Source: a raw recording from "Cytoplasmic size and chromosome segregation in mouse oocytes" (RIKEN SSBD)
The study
The authors artificially decrease or increase the cytoplasm of mouse oocytes, film controls alongside, and ask whether cytoplasmic volume matters for the acentrosomal spindle and for chromosome segregation in meiosis I.

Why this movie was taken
It is one of many live confocal recordings made to compare oocytes of different cytoplasmic size. Whether this oocyte is halved, doubled or a control was not recorded, nor was the stage at the first frame. Left panel: fluorescence, a maximum projection of 11 planes 4 µm apart, so depth is lost. The archive names no markers: green (EGFP) is probably spindle microtubules and magenta (mCherry) probably chromosomes, both inferred. Right panel: transmitted light, middle plane only. Each panel covers 53 µm (0.119 µm per pixel in the original). There are 200 frames, about 5.02 min apart, from 0 to 1000 min; 15 missing frames are black. Jumps of the whole field are probably the microscope re-centring on the chromosomes. Images are smoothed, gamma 0.8, with fixed contrast per channel; bleaching is uncorrected, and a weak channel can show mostly background.

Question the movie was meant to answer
How do the spindle and chromosomes behave over time in this oocyte, for comparison with oocytes of other cytoplasmic sizes?

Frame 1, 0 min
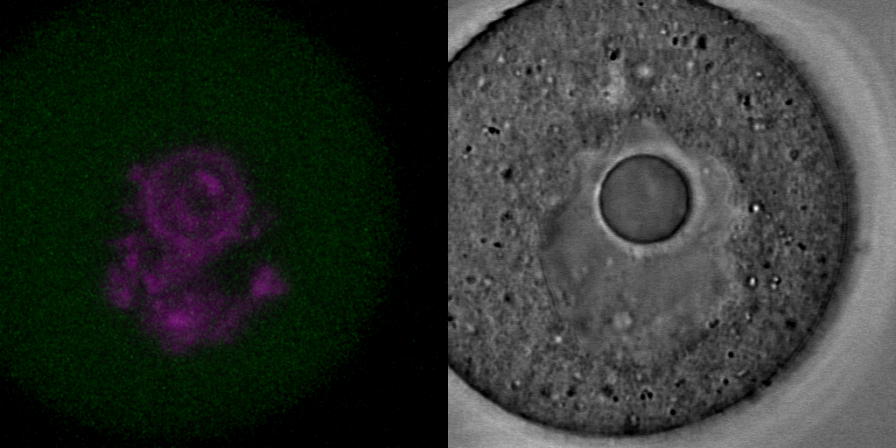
This is a mouse oocyte about to enter meiosis I, still with its large nucleus, the germinal vesicle. Normally the nuclear envelope breaks down, the chromosomes condense as paired bivalents, and microtubules nucleate around them from many acentriolar organizing centres, since the oocyte has no centrosomes. Over hours, these sort into a bipolar spindle that aligns the bivalents, migrates to the cortex and expels half of each pair in a small polar body. The experiment asks whether cytoplasmic volume affects how well this machinery assembles and segregates chromosomes.

The germinal vesicle remains as a smooth, organelle-poor area holding one round nucleolus about 11 µm wide. Its scalloped outline suggests an envelope that is folding, perhaps close to breakdown. The inferred chromosome marker rings the nucleolus and forms clumps elsewhere in the nucleus, resembling the "surrounded nucleolus" state known from fully grown, transcriptionally silent oocytes; no separate bivalents are resolved. The inferred microtubule marker is diffuse in the cytoplasm and weaker over part of the nucleus, with no asters or spindle. The cell is about 53–54 µm across both in the focal plane and in the projection through depth, against 70–80 µm for ordinary mouse oocytes (PMC4728387). That is roughly 30–45% of their volume, and no zona pellucida is visible, so it is probably a halved oocyte.

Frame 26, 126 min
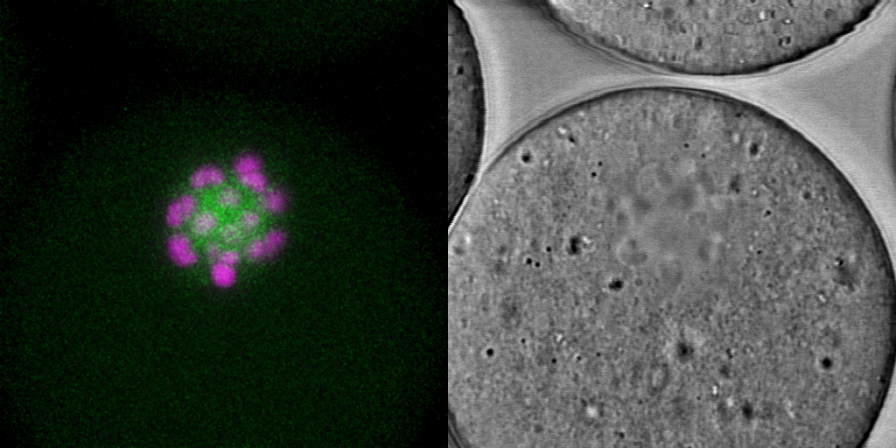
The oocyte has committed to meiosis I, and its bivalents are now arranged over the outside of a central microtubule mass. The germinal vesicle and nucleolus are still present at 10 min and gone by 15 min, probably as rising CDK1 activity disassembles the envelope. The chromatin condenses into clumps that draw together by 40 min, with no microtubule accumulation yet. By 50 min the inferred microtubule marker gathers around them, with a tail on one side that persists to about 85 min, when the clumps have separated into individual bodies.

The bodies then spread to the rim of a ball about 15 µm across, with fainter ones over its middle. This resembles the prometaphase belt known in mouse oocytes, where chromosome arms are probably pushed outward, but the projection cannot separate a belt from a shell. No poles are visible.

From 60 to 126 min the assembly shifts from near the cell centre to about 14–16 µm from the nearest cortex, as early migration or a turning cell could produce. The cell still measures about 53–54 µm, consistent with a halved oocyte.

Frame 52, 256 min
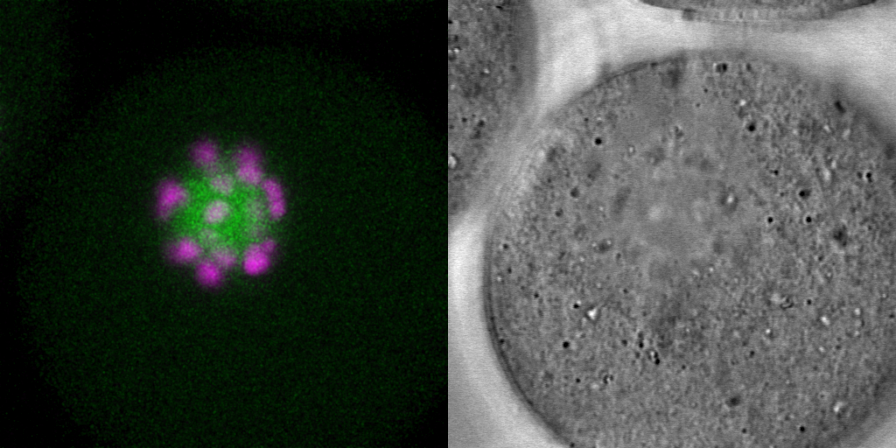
The oocyte stays in prometaphase: about four hours after its nuclear envelope broke down, the bivalents still surround the microtubule mass, and none have segregated. The inferred microtubule signal changes little, staying within about 10% of its earlier density, so the mass has probably reached a balance of polymerisation and loss. The bivalents shift and regroup along the rim, probably as unstable attachments form and release.

The main change is over the middle: several bodies lie there until about 211 min, but by 236–256 min one stands out, with only fainter ones near it. The rest form a ring about 15–18 µm across. Bivalents gathering into a belt seen end-on would look like this, with a spindle axis pointing along the viewing direction. No poles are visible, but the projection would hide them in that orientation, so a still-unpolarised ball also remains possible.

The assembly drifts back inward, from about 14–16 to 19–20 µm from the nearest cortex, so the earlier displacement was not lasting migration; cell turning may have produced both shifts. Surrounding granules rearrange between frames, indicating active cytoplasm, while the spindle keeps its organelle-poor surroundings.

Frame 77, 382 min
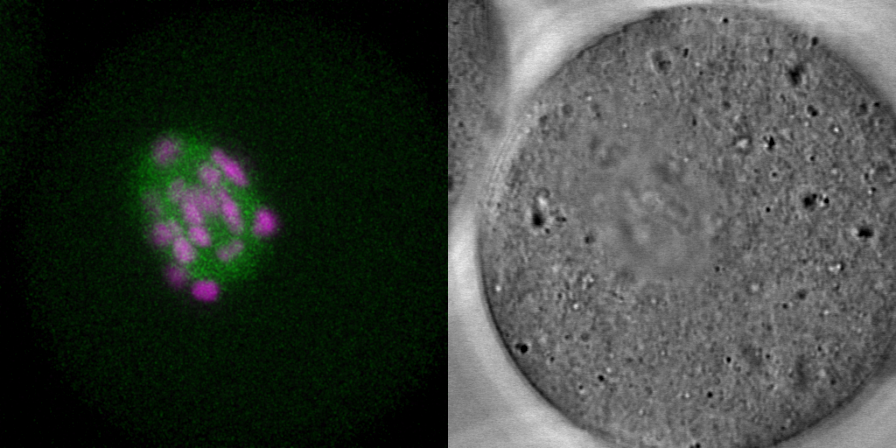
The oocyte's spindle is probably becoming bipolar, about six hours after its nuclear envelope broke down. Until 342 min the bivalents still ring a rounded microtubule mass, with one or two over its middle. By 362 min that ring looks tilted and the inferred microtubules bulge beyond it, mainly on one side. By 382 min the mass is an oval about 19 by 13 µm, with microtubules reaching past most bivalents at both ends.

Many bivalents are now elongated roughly parallel to the oval's long axis, as expected if opposing kinetochore fibres are stretching them, although attachments are not resolved. Others lie near the ends or flanks, so there is no tight metaphase plate and no segregation.

The tilting ring favours the earlier end-on belt reading. Rotation may therefore have exposed an already elongated spindle; motor-driven sorting and genuine elongation could also contribute. The assembly remains off-centre but moves no closer to the cortex in this plane.

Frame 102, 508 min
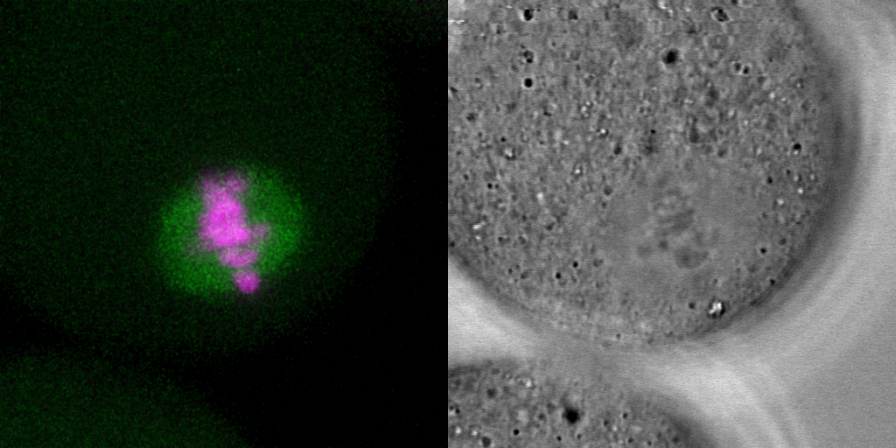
The oocyte has gathered most bivalents into a broad metaphase-like band across a bipolar spindle, about eight hours after its envelope broke down. By 402 min, several bivalents already lie side by side across the spindle middle, with stragglers at its flanks, and by 422 min most form a central cluster. They look more scattered at 467–487 min, with the inferred microtubules protruding mainly on one side; a tilted spindle could explain this, as could temporary loss of alignment. By 508 min the band spans nearly the spindle's width, with microtubules on both sides. Congression probably reflects kinetochores gaining attachments to opposite poles, balanced by forces on chromosome arms.

The band is still ragged and no homologues have separated, so anaphase has not begun. The barrel, about 17 by 15 µm, has broad, unfocused ends, as expected without centrosomes. It now lies roughly 12–13 µm from the nearest cortex in this plane, perhaps through early actin-dependent migration, although cell rotation remains possible.

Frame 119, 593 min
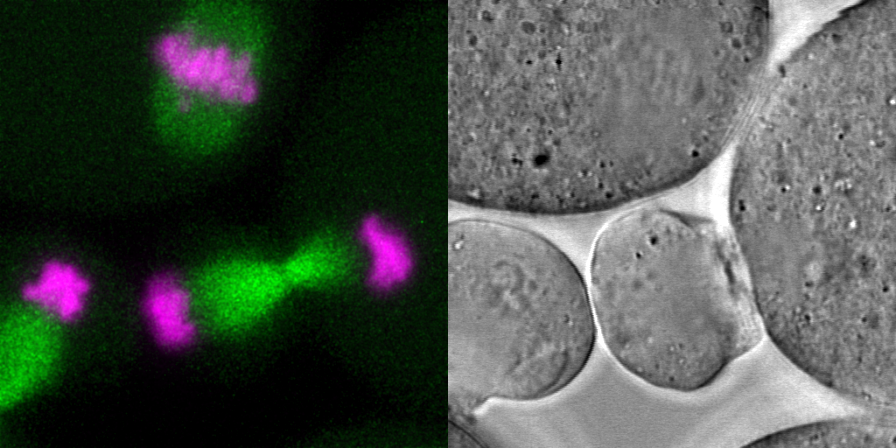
The oocyte enters anaphase I between 558 and 563 min, about nine hours after its envelope broke down. From 508 to 558 min its plate holds but stays imperfect: one bivalent lies clearly poleward of it at 538–543 min, and at 553 one still lies apart at the spindle's edge, closer to the plate by 558. At 563 two sets of homologues lie about 7 µm apart, presumably because APC/C activation let separase cut arm cohesin. The checkpoint of mouse oocytes is known to respond only weakly to a few misaligned chromosomes (PMC3898714).

The spindle centre is still about 16 µm from the cortex at onset, so elongation itself probably carries one pole outward. By 568 min the sets are almost 18 µm apart, a separation of about 2 µm per minute, and a polar body is already bulging over the outer set. Separation then slows, reaching 24 µm at 578 min and 27 µm at 588–593. The midzone pinches at the cell boundary from 578 min, as a contractile ring would produce, and the polar body grows to about 19 µm wide. One chromosome arm trails on the oocyte side until 578 min but not at 593.

Both signals brighten sharply from 573 min, possibly through midzone bundling and chromatin compaction, or because the division lies in more favourable planes. The spindle axis and neighbouring cells carry over through 563–573 min, so this is probably the same oocyte. One neighbour is in anaphase by 568 min; another is still in metaphase at 593.

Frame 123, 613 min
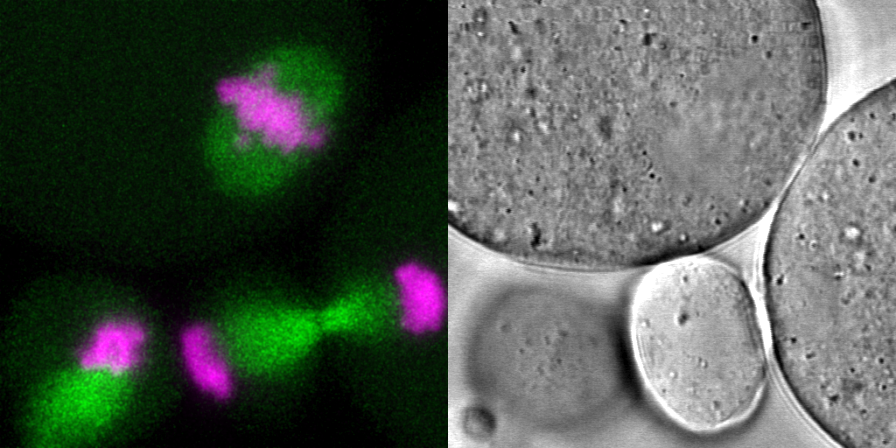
The oocyte holds in telophase I, with most spindle elongation already finished. Its homologue sets stay about 27 µm apart, one 12 µm inside the oocyte and the other at the polar body's far edge. The inferred microtubule marker forms a waist about 3 µm wide at the cell boundary, probably midzone bundles gathered by a contractile ring. That link persists at 613 min, so abscission is not evident. Neither set shows lagging chromatin or a chromatin bridge.

The polar body's folded contact side smooths and the cell becomes a neat oval about 15 by 20 µm, as cortical tension could produce after furrow closure. Its chromatin looks thinner, through compaction or rotation. Slight midzone dimming could mean microtubule loss or a change in depth.

A neighbouring polar body has a similar midzone, with its own neck at 598 min. The oocyte in metaphase has still not segregated, and a few chromosome arms project from its plate.

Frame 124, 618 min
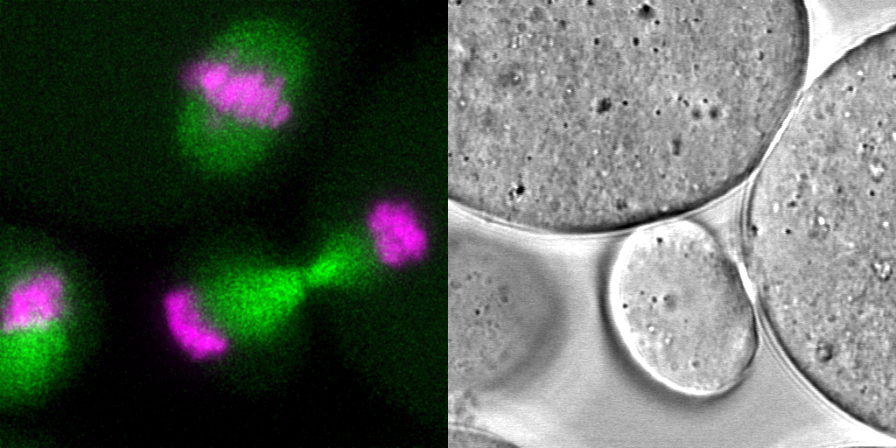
The dividing oocyte stays in telophase I, with its homologue sets still about 27 µm apart, so there is no sign that anaphase B is continuing in this projection. The narrow microtubule waist persists at the boundary, about 12 µm from the oocyte's set, so abscission is still not evident. Bundled midzone microtubules probably resist further closure of the contractile ring.

The polar body's chromatin now appears as a crescent open toward the midzone, while the oocyte's set looks rounder. The whole division axis turns by about 7°, so tilting could account for much of this. Chromosome arms bending within a set pressed toward the far cortex could also contribute. Neither set decondenses visibly.

The neighbouring polar body moves about 7 µm further away, carrying its chromatin and midzone together, which suggests cell movement rather than segregation. The metaphase oocyte keeps its homologues joined; its plate looks slightly more even, through better alignment or rotation.

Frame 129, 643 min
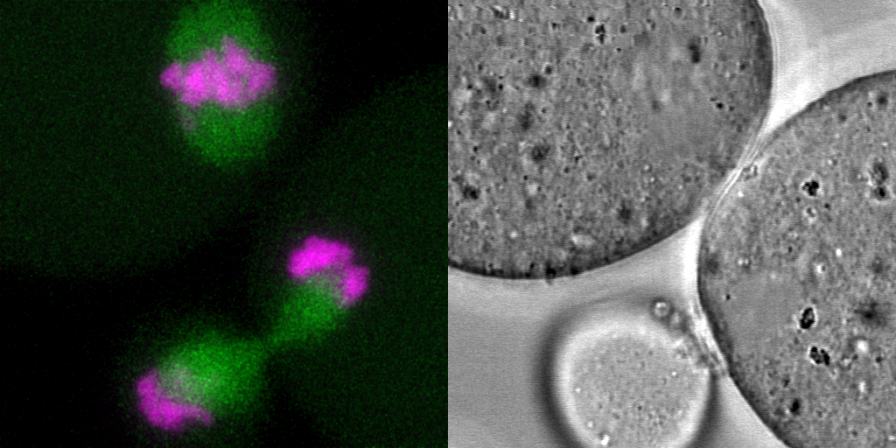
The dividing oocyte remains in telophase I, but anaphase B resumes after its pause: the homologue sets, held near 27 µm until 618 min, reach about 30 µm apart at 633. Meanwhile the microtubule waist narrows from 2.6 to about 2 µm. The apparent return to about 25 µm by 643 is probably tilt, since the polar body also leaves the transmitted-light focal plane. A slim gap with small vesicle-like bodies opens between polar body and oocyte by 628–638 min, so the cells now seem to touch less, perhaps joined mainly through their neck.

The inferred microtubule link dims at 638–643 min. Midzone disassembly before abscission could cause this, as could tilt, and separation is not resolved. The oocyte's chromatin becomes an open arc, then a lobed mass, without obvious decondensation.

The neighbouring oocyte stays in metaphase. From 623 to 638 min its bivalents look elongated along the spindle, with one body off the plate, before the band tightens at 643. Spindle turning contributes to this view, but its earlier evenness did not mark stable alignment.

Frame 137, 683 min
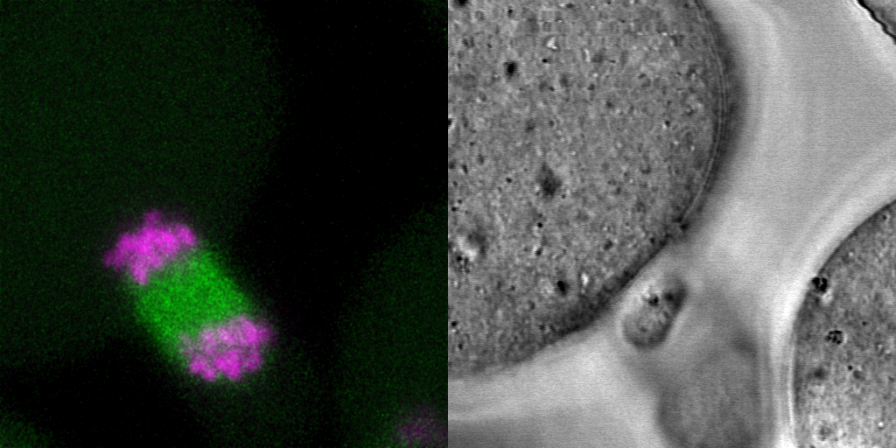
The upper oocyte, in metaphase until now, has probably entered anaphase I between 673 and 683 min. Its two homologue sets lie about 15 µm apart, with dense midzone microtubules between them and no laggard visible. The outer set lies beyond the in-focus cell outline, in a blurred protrusion, so a polar body is probably forming out of this plane. The midzone is still broad, suggesting the contractile ring has not yet gathered it. At 668–673 min the band is broad but still single, and a faint body lies poleward of it at 673, so this oocyte too may start anaphase before full alignment. One frame is missing and the cells shift, so identity is likely but not certain.

In the first oocyte to divide, the retained chromatin opens from an arc at 648 min into scattered bodies around a microtubule mass by 658–663, then two bands at 668. This probably starts meiosis II spindle assembly, since mouse oocytes normally skip nuclear re-formation, though rotation contributes. Its polar body leaves view, so abscission remains unseen.

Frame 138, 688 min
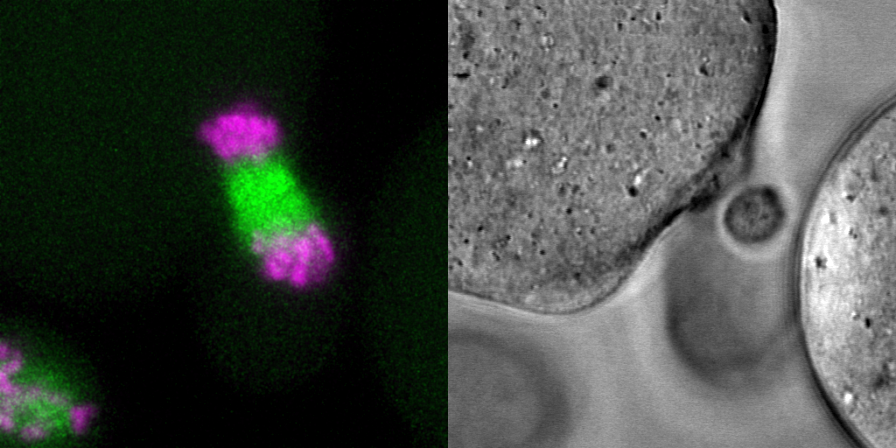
The upper oocyte is progressing through anaphase I as its polar body rounds up. The homologue sets move only from about 15 to 16 µm apart, so most of the separation visible in this projection came before 683 min, though a tilted axis would shorten the distance. The midzone narrows from roughly 11 to 9 µm and its inferred microtubule signal brightens. Antiparallel bundling and the start of contractile-ring squeezing could explain this, but there is still no waist, and a change in depth could add to the brightening.

The midzone straddles the cell boundary. The outer set lies in a rounded, out-of-focus body about 15 µm wide, strengthening the polar-body reading. The inner set becomes more compact and loses its projecting arms, through clustering or rotation. No chromosome lags in the midzone.

Re-centring also brings in scattered chromosomes around microtubules, inside a small, round, blurred cell on the opposite side from the first oocyte. This is probably a polar body: its place relative to the upper oocyte matches the neighbouring polar body seen at 618 min. Small cells of this kind can therefore probably assemble microtubules around their chromosomes.

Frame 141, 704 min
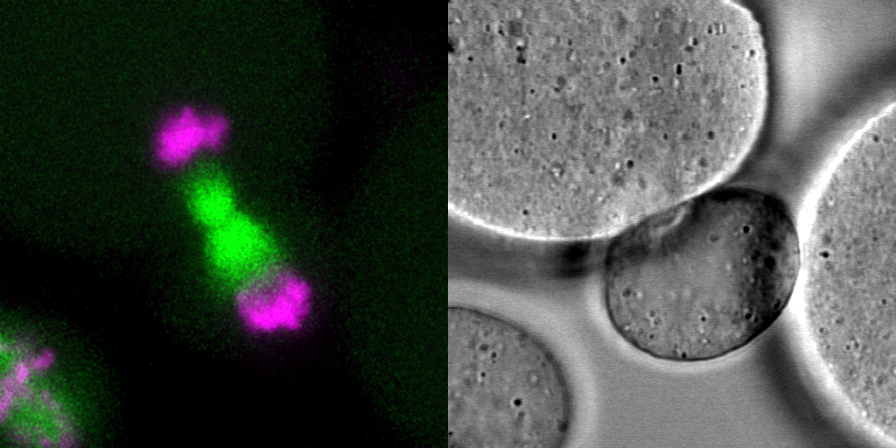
The upper oocyte resumes anaphase B and its contractile ring starts to constrict the midzone. Its homologue sets move from about 16 to 19.5 µm apart by 693 min, then more slowly to about 22 µm at 704. Antiparallel microtubule sliding probably drives this, although the polar body comes into focus in the first step, so levelling of a tilted axis may contribute. The earlier slow step therefore did not mark the end of separation.

The midzone narrows to about 6–7 µm by 693 min and forms a clear waist of about 4–5 µm by 704, beside a fold where polar body and oocyte touch. This supports furrow ingression, but the microtubule link persists. Microtubules withdraw from the oocyte's set, while those in the polar body still fan toward theirs. No chromosome lags.

The polar body is now about 20–23 µm across. The edge cell's tight curvature, now in better focus, fits a second polar body of similar size.

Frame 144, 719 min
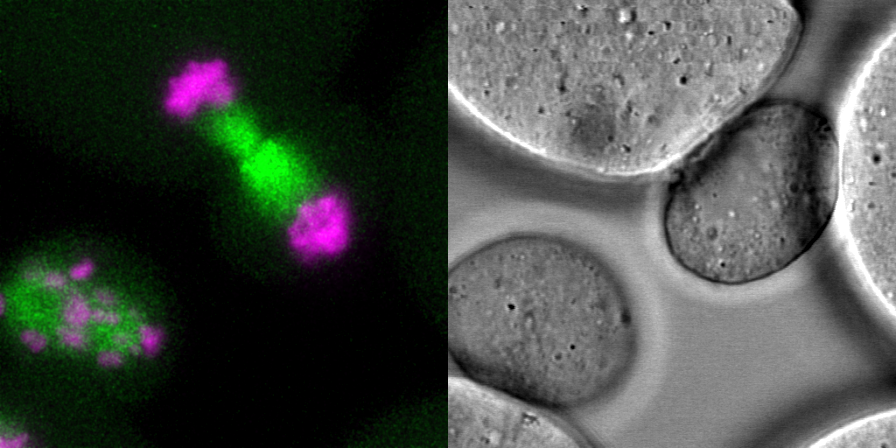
The upper oocyte has reached telophase I: anaphase B has stalled or finished, and its midzone is becoming a midbody-like link. The homologue sets stay about 22 µm apart throughout, while the division axis turns by about 14°. The waist stays about 3–4 µm wide, and from 709 min a thin, dimmer line crosses it. Dense overlap proteins that exclude the inferred microtubule marker could cause this, as could ingressing membrane. Microtubules continue across it, so abscission is not evident.

In the polar body, microtubules overlap the chromatin less, probably through depolymerisation at their outer ends. Its chromatin changes from a crescent to a rounded, partly ring-like mass, through clustering or turning. The contact fold also smooths.

The edge cell now shows a small outline, at least 22 by 20 µm, enclosing about ten or more scattered chromosomes around a spindle-like mass. This strengthens the polar-body reading; polar bodies can assemble microtubules around their chromosomes.

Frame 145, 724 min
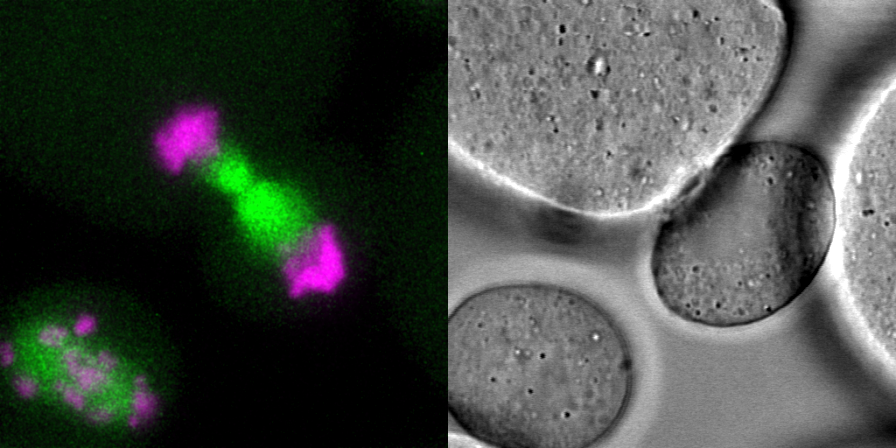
The upper oocyte holds in telophase I, with its midbody-like link intact. Its homologue sets stay about 21–22 µm apart while the division axis turns by about 5°, so anaphase B has paused or ended; the distance alone cannot say which, since the first oocyte also paused before elongating further. The waist remains about 3–4 µm wide where oocyte and polar body touch, and microtubules still run through it, so neither further constriction nor abscission is evident. Bundled microtubules probably keep the neck open.

On the oocyte side, the inferred microtubules look more compact and brighter beside the waist, through bundling with loss of outer ends or through tilt. In the polar body they still fan toward the chromatin, within a clearer zone from which granules seem excluded.

The polar body's chromatin again forms a crescent open toward the midzone. Its rounding at 719 min was therefore probably turning rather than lasting clustering. Neither set visibly decondenses.

The edge cell keeps scattered chromosomes around its microtubule mass, with no plate, so its spindle-like structure has not aligned them.

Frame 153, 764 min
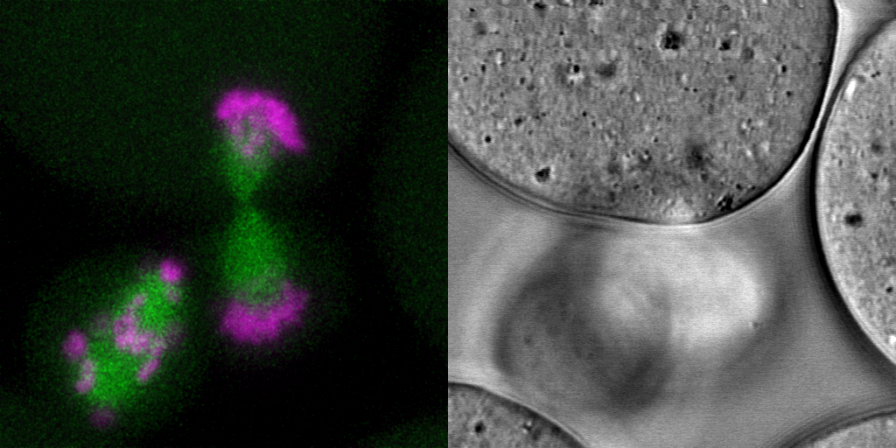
The upper oocyte remains in telophase I, but its spindle elongates again while its midzone thins and loses microtubules as it matures toward a midbody. The homologue sets separate from about 21 to 27 µm by 749 min while the polar body stays in focus, so anaphase B had paused rather than ended. The later drop to 23 µm is probably tilt.

The waist narrows from about 3.5 µm to about 2 µm by 754–764 min. The midzone half in the polar body holds about twice the inferred microtubule signal of the oocyte half from the start, and both halves fade together until 749 min, after which the polar body's half loses more. Depolymerisation while the contractile ring closes would explain this, although the late dimming coincides with the polar body leaving focus. A faint link persists, so abscission is not resolved.

The oocyte's chromatin opens into an arc with microtubules reaching inside, perhaps beginning meiosis II reorganisation, as in the first oocyte.

The smaller cell, now seen whole, is round and about 22 µm wide, which supports a polar body. Its microtubule mass turns and by 744–764 min looks like an elongated, bipolar spindle, with a chromosome or two near each end and the rest strewn along its middle, so no proper plate has formed.

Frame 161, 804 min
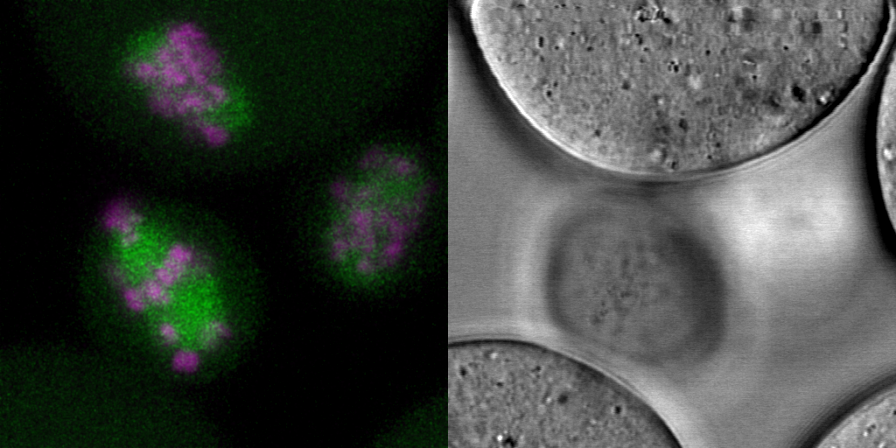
The upper oocyte passes from telophase I straight into building its meiosis II spindle, with no nucleus re-forming. The chromatin arc still faces a faint midzone link at 769 min. By 779–784 min it has opened into separate bodies around a microtubule mass, with a dense lump toward the polar body that may be leftover midzone or a forming pole. By 789 min the inferred microtubules extend past the chromosomes at both ends, giving a bipolar-looking spindle, now about 16 µm long. Persisting or rebounding CDK1 activity probably keeps chromosomes condensed. They remain scattered, without a plate.

The link is no longer visible from 789 min, and the polar body shifts sideways by 799, consistent with abscission, although a microtubule-free bridge could remain. Its chromosomes also disperse around weaker microtubules, suggesting its cytoplasm is in a similar M-phase state.

The smaller cell now has a partial central band between two microtubule lobes, with chromosomes stranded at both ends; its spindle therefore aligns some chromosomes, unless turning merely revealed this.

